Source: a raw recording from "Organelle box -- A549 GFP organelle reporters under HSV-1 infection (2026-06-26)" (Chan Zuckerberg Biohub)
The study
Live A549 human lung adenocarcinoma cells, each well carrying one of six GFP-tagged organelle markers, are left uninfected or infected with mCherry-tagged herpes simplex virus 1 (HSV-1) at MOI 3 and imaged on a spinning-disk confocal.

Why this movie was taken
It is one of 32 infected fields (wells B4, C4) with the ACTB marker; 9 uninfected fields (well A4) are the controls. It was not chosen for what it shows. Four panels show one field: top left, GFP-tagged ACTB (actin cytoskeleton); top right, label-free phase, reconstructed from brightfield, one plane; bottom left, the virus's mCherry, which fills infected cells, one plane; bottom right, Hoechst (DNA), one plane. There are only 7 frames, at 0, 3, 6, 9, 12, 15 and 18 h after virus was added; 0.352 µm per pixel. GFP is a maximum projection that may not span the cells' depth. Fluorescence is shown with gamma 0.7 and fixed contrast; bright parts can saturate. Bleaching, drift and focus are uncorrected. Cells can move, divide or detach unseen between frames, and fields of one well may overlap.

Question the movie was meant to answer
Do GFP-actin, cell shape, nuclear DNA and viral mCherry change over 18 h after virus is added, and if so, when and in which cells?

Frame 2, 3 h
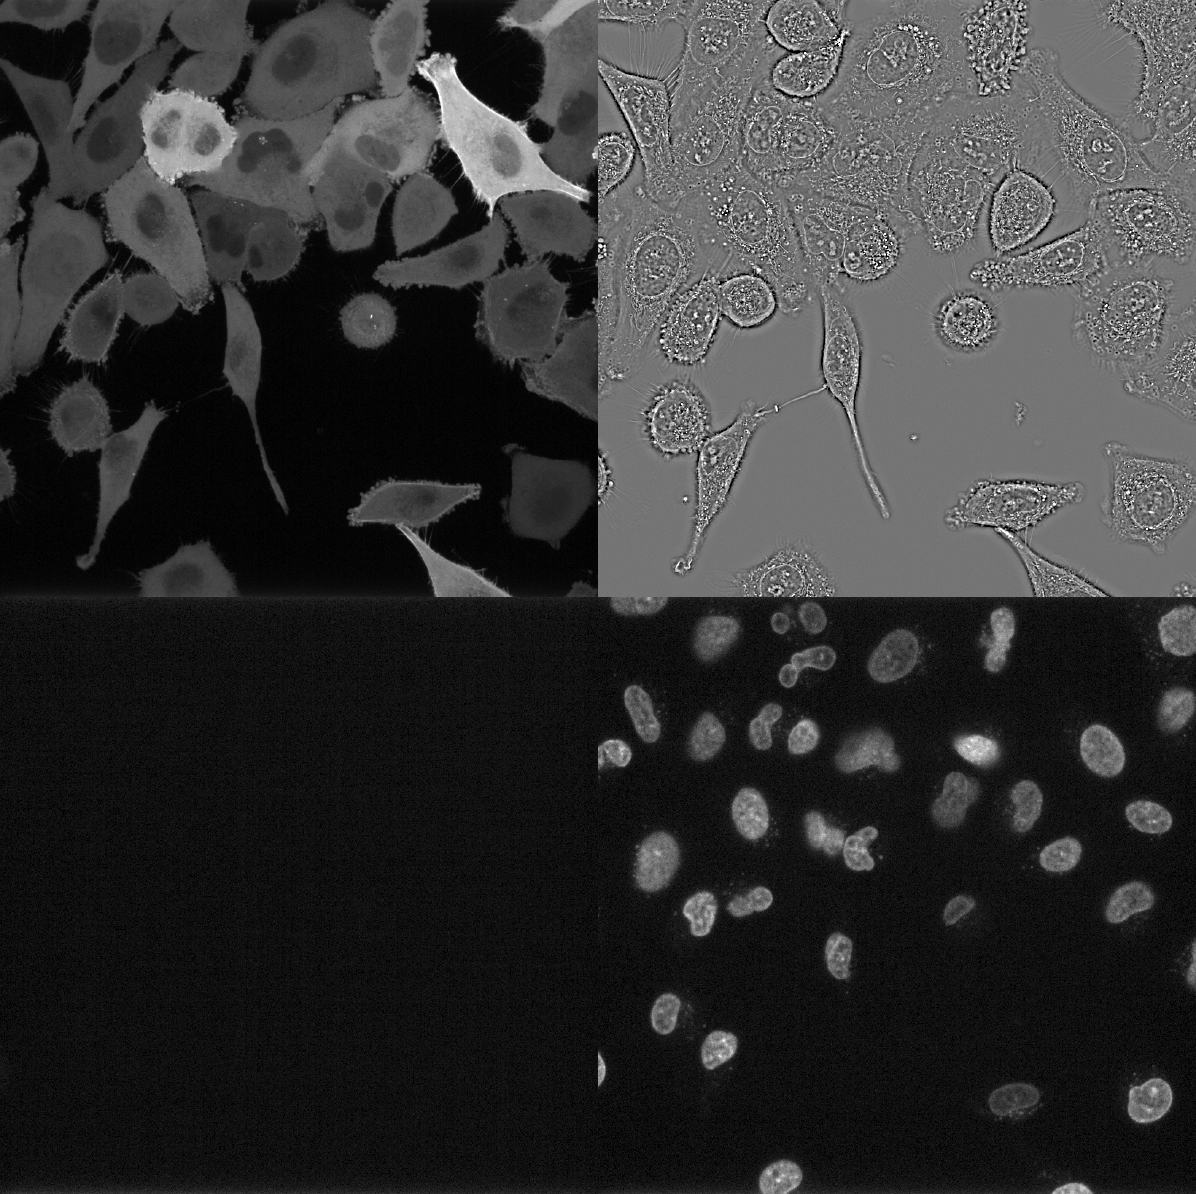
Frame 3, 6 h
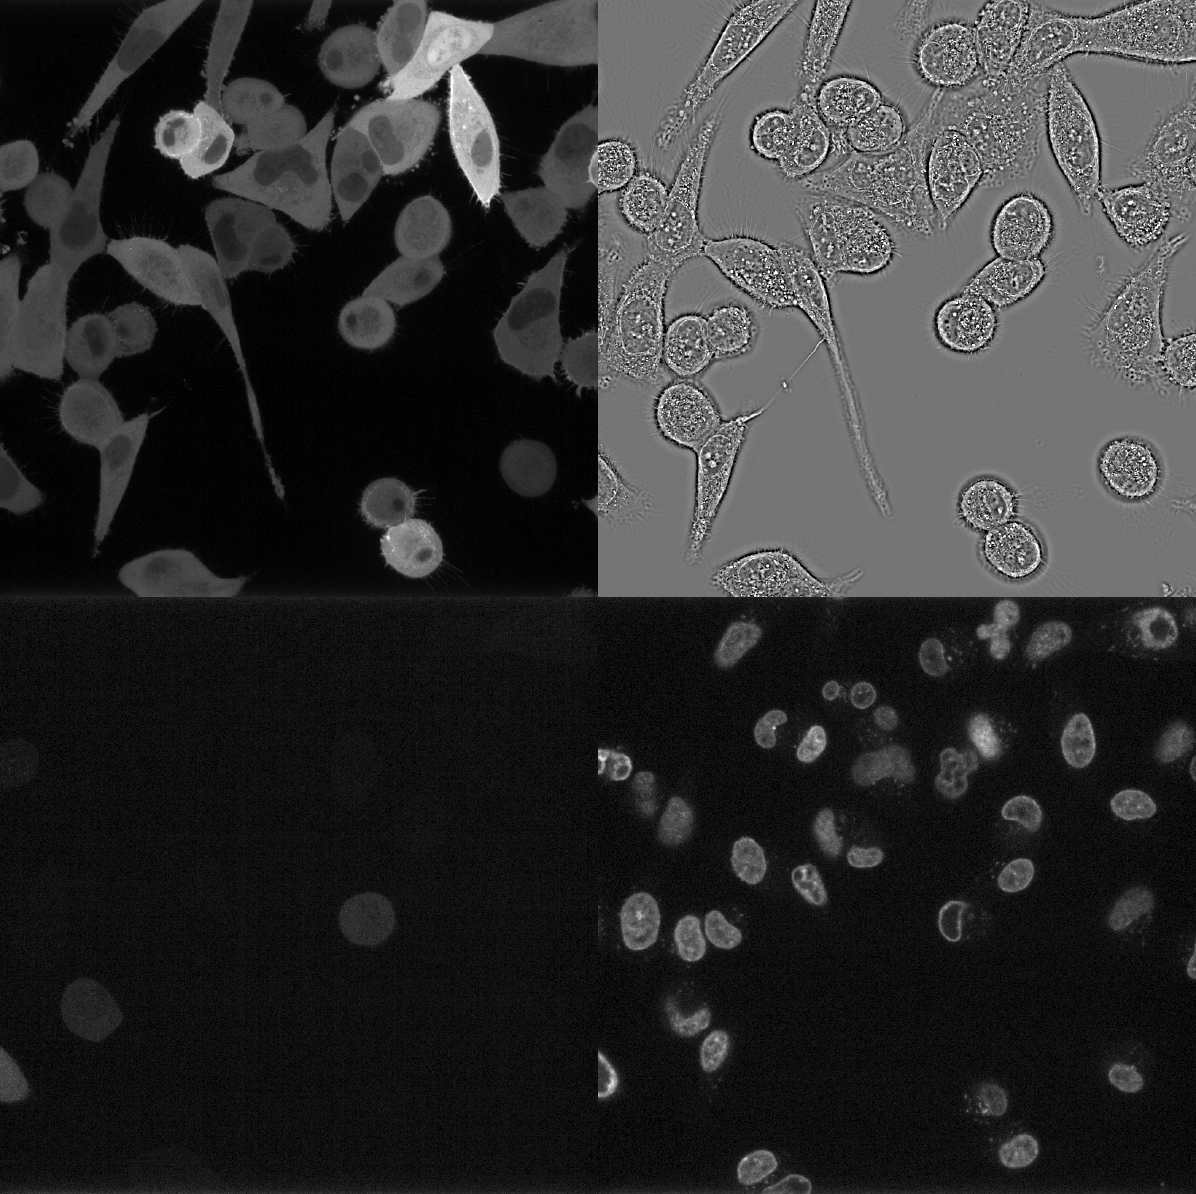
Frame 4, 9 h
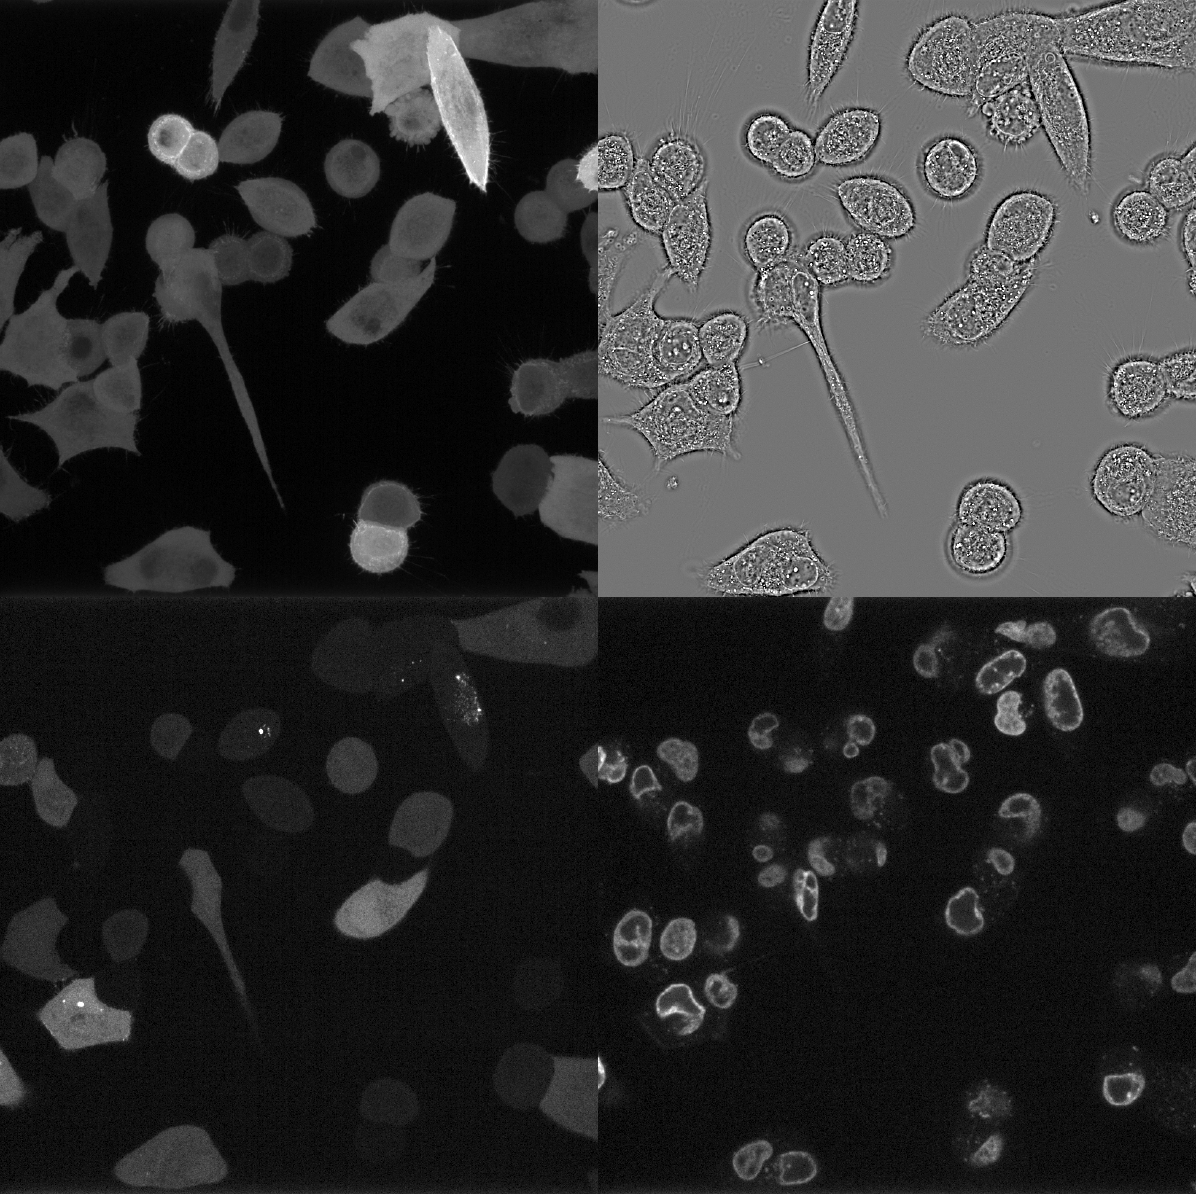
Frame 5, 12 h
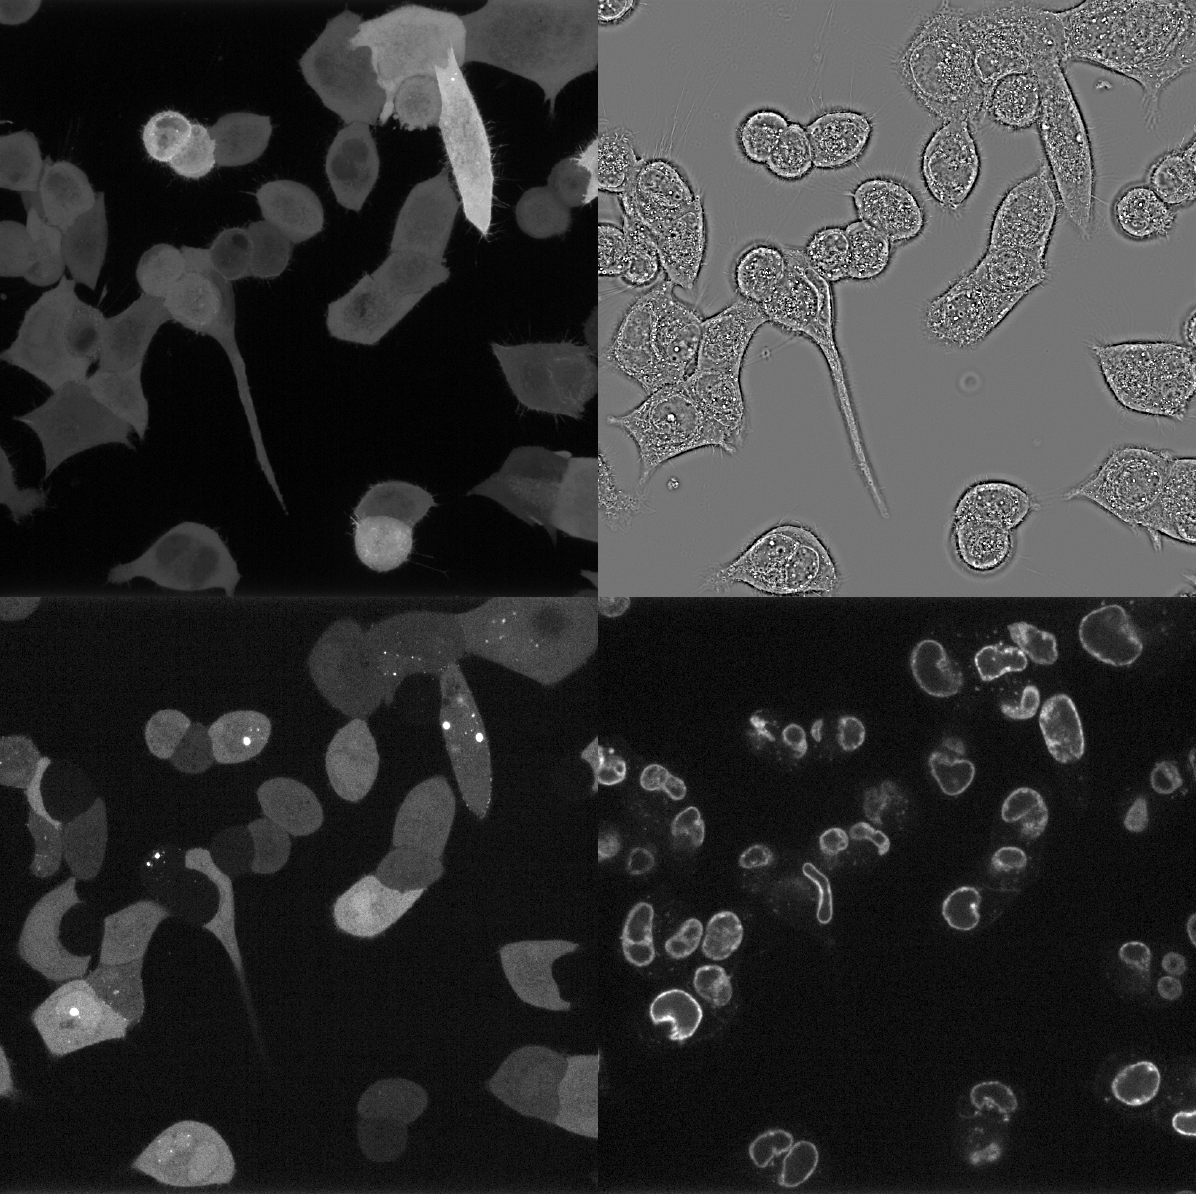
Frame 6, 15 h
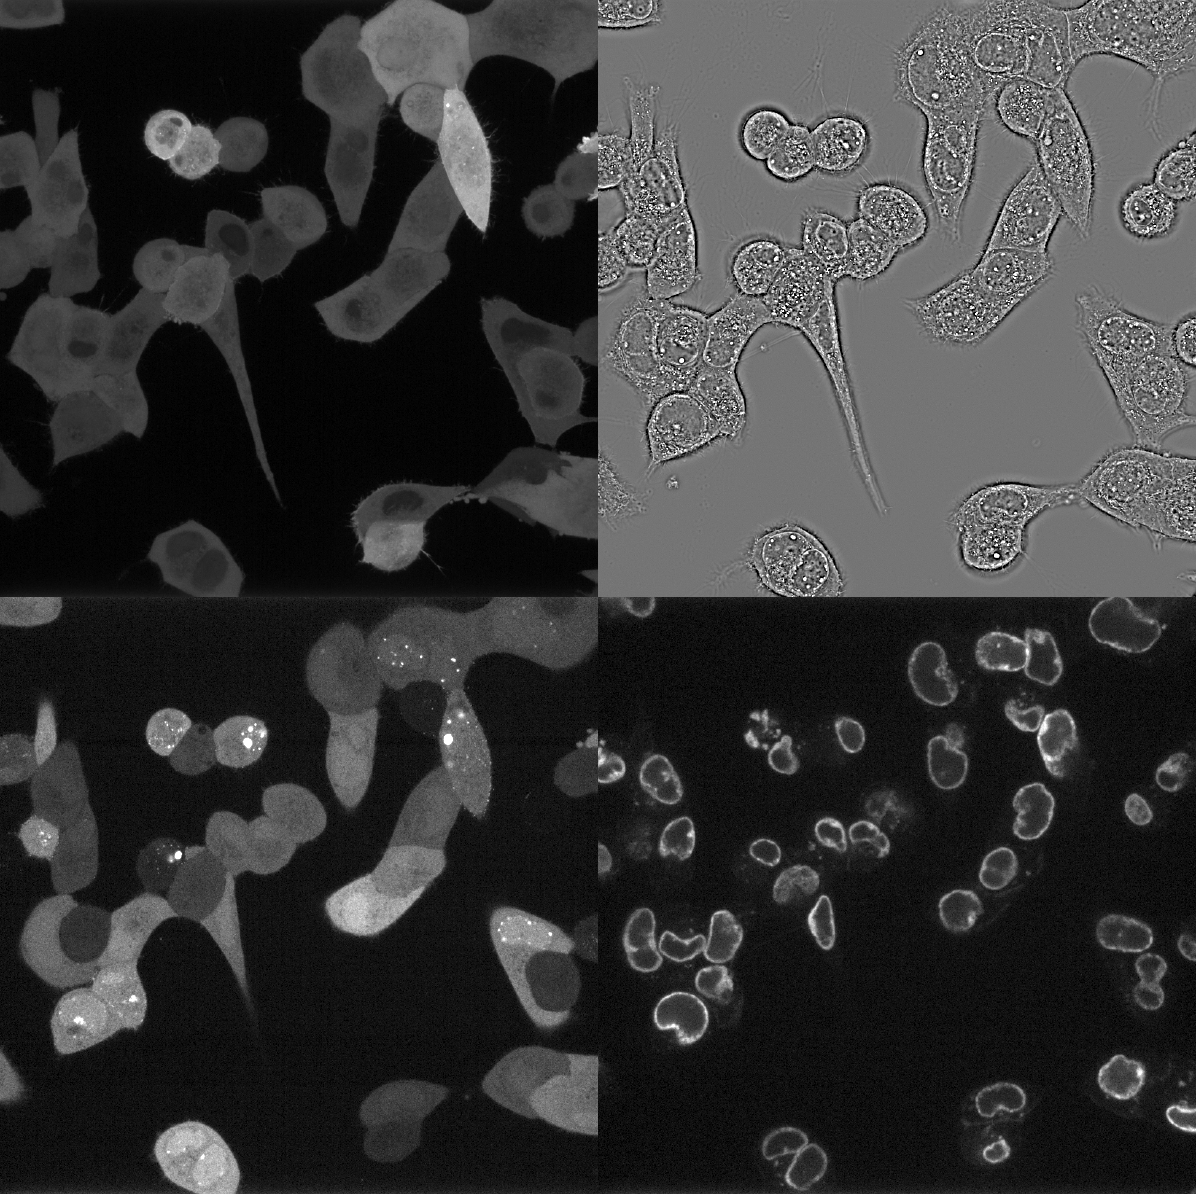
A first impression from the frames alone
Cells that first express mCherry re-spread and become the brightest expressers while neighbours are still rounding. Seen: two rounded cells with weak mCherry at 6 h sit where flat cells with the strongest mCherry lie at 9 h. Neighbours with less or no mCherry are still rounding or round then. Known: HSV-1 cytopathic effect is usually described as progressive rounding. Inference: rounding may be an early, transient phase (entry, inoculum or early products) that ends as the programme advances, so re-spreading would mark a more advanced infection. Identity across 3 h gaps rests on position, but the flat cells have no obvious other source.

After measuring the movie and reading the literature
Herpes-infected cells round up, then many spread again
In four filmed fields of herpes-infected lung cells, 31 of 46 cells that had balled up by 6 hours and could be followed spread out again by 15 hours while the virus marker rose in the fields, but whether the virus's own progress sets the moment of spreading is not shown.

What cannot be decided comes first. There is no UV-inactivated virus, viral inhibitor or matched mock inoculum, and frames are 3 h apart, so the cause of rounding and of recovery is untested.

The two events that the first reader described are real. Both named cells change from smooth discs at 6 h to flat, cornered cells at 9 h in phase, actin-GFP and mCherry, with single interphase nuclei. Their mCherry outlines grow by about 40 to 50% and lose circularity. Both were round at 3 h, before mCherry was visible.

They are not special. In four infected fields, 31 of 46 trackable cells that were round at 6 h had re-spread by 15 h; 15 had not and 9 were lost. An unscored detector agrees: strict round-cell counts go 9, 32, 26, 16, 11 from 3 to 15 h, then 17 at 18 h, against at most 2 per frame in two uninfected fields. Cell-covered area falls until 9 h in 4/4 infected fields and regains 3 to 4 points by 15 h, but two fields lose that again by 18 h. Recovery is thus common but partial, and perhaps temporary.

Does viral progress set the time? By visual scoring, 6/12 cells with mCherry at 6 h had re-spread by 9 h against 2/34 without (p=0.002; p=0.018 without the index cells). Much speaks against a firm link: if untrackable cells all went the other way p is 0.17; the groups are equal by 12 and 15 h; the rank correlation is weak (p=0.06); an admittedly poor halo score shows nothing (p=0.93); mCherry at 9 h does not predict spreading by 12 h (p=0.47). I had also seen mCherry before scoring.

Single cells break the rule. In C4_6 the brightest round cell at 6 h stays round at 9 h, elongates, then rounds again; the earliest expresser is flat to 6 h and then rounds. In the main movie a cell never seen rounded becomes as bright as the index cell.

The best account is a partly reversible rounding in the infected wells that cells leave at different times. Uneven infection timing is a reasonable inference, since onset varies by over 3 h. Neighbour contact and inoculum effects stay open.

The record reports none of this. The nearest opened paper shows contraction and re-spreading with vaccinia; HSV-1 F-actin rises at 6 h and falls at 12 h, a lead only. What is left as new is the sequence in HSV-1-infected A549 cells.

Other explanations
1. Re-spreading marks an advanced viral programme (first reader). For: 6/12 vs 2/34 above. Against: the tests listed there, and exceptions. C4_6 (74,284), the brightest round cell scored at 6 h, is still round at 9 h (circularity 0.91), elongates at 12 h and is round again in phase at 15 to 18 h; C4_1 (84,455) stays compact and turns spiky; C4_6 (130,455), the earliest expresser seen (mCherry at 3 h), is flat to 6 h and rounds by 9 to 12 h, the reverse order. About 20 to 25%.
2. Reaction to inoculum, handling or light, recovering irrespective of viral genes. For: rounding precedes visible mCherry; 23/34 cells without mCherry at 6 h also re-spread by 15 h (many turn positive later). Against: absent in the uninfected well, whose inoculum matching is unknown. About 25% as a contributor.
3. Contact-driven flattening: spreading cells often join chains; the gap cell touches its neighbour at 6 h. Not tested. About 30% as a contributor.
4. Mitosis: rejected for the two named cells; not checked for each of the other 53.
5. Identity swap across 3 h: under 10% for the two named cells, higher for the others.
6. Projection, focus, display: GFP is a maximum projection, phase and mCherry are single planes. Shape changes together in all three, so projection did not create it. Focus affects halo strength and may affect counts; gamma affects grey ratios, not rank.

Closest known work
Nearest: PMC5425256 (opened, passages). Vaccinia makes HeLa cells contract, maximal near 3 h 40 min, then infected cells respread, with gain and loss of protein F11. Same: transient contraction then re-spreading in infected cells. Differs: a poxvirus and another cell line. Left as new: the same sequence in HSV-1-infected A549.
PMC13431605 (opened, passages): HSV-1 F-actin +47% at 6 h, -46% at 12 h, linked to US3. Same virus and similar timing; differs: actin content, no rounding and recovery in the passages read.
PMC5215335 (opened, passages): HSV-1 pUL7-pUL51 stabilises focal adhesions and slows rounding; a mechanism lead, no re-spreading in the passages.
PMC6249643 (opened, passages): HSV-1 cytopathic effect in HeLa from 8 to 10 h; mentions rounding early and flattening late for vaccinia only.
PMC5671993 (opened; abstract): onset of HSV-1 gene expression varies by over 3 h between cells.
PMC2882321 (opened): no match for rounding terms.

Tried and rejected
Automatic halo score in place of visual scoring: median 9 h halo 4.7, 7.1, 23.3, 9.7 for spread by 9, by 12, by 15, never. It does not order the classes properly because its window catches neighbours, so its null for mCherry (p=0.93) is weak. Cut-off sensitivity: visual association p 0.002 to 0.03 for 17 to 30 grey. Untrackable cells (3 positive, 6 negative): p ranges from 0.00003 (best case) to 0.17 (worst case). The scorer had already seen the mCherry images, so hiding was imperfect, and one person scored. C4_6 (74,284) was scored 'never' although it elongated at 12 h; rescoring it would make 32/46. mCherry outlines of that cell and of (130,455) merge with neighbours at some later frames and cut-offs and were not used there. Only 3 of the 31 other infected fields were opened. Ten searches found no HSV-1 report of rounding then recovery, which is not proof of absence.

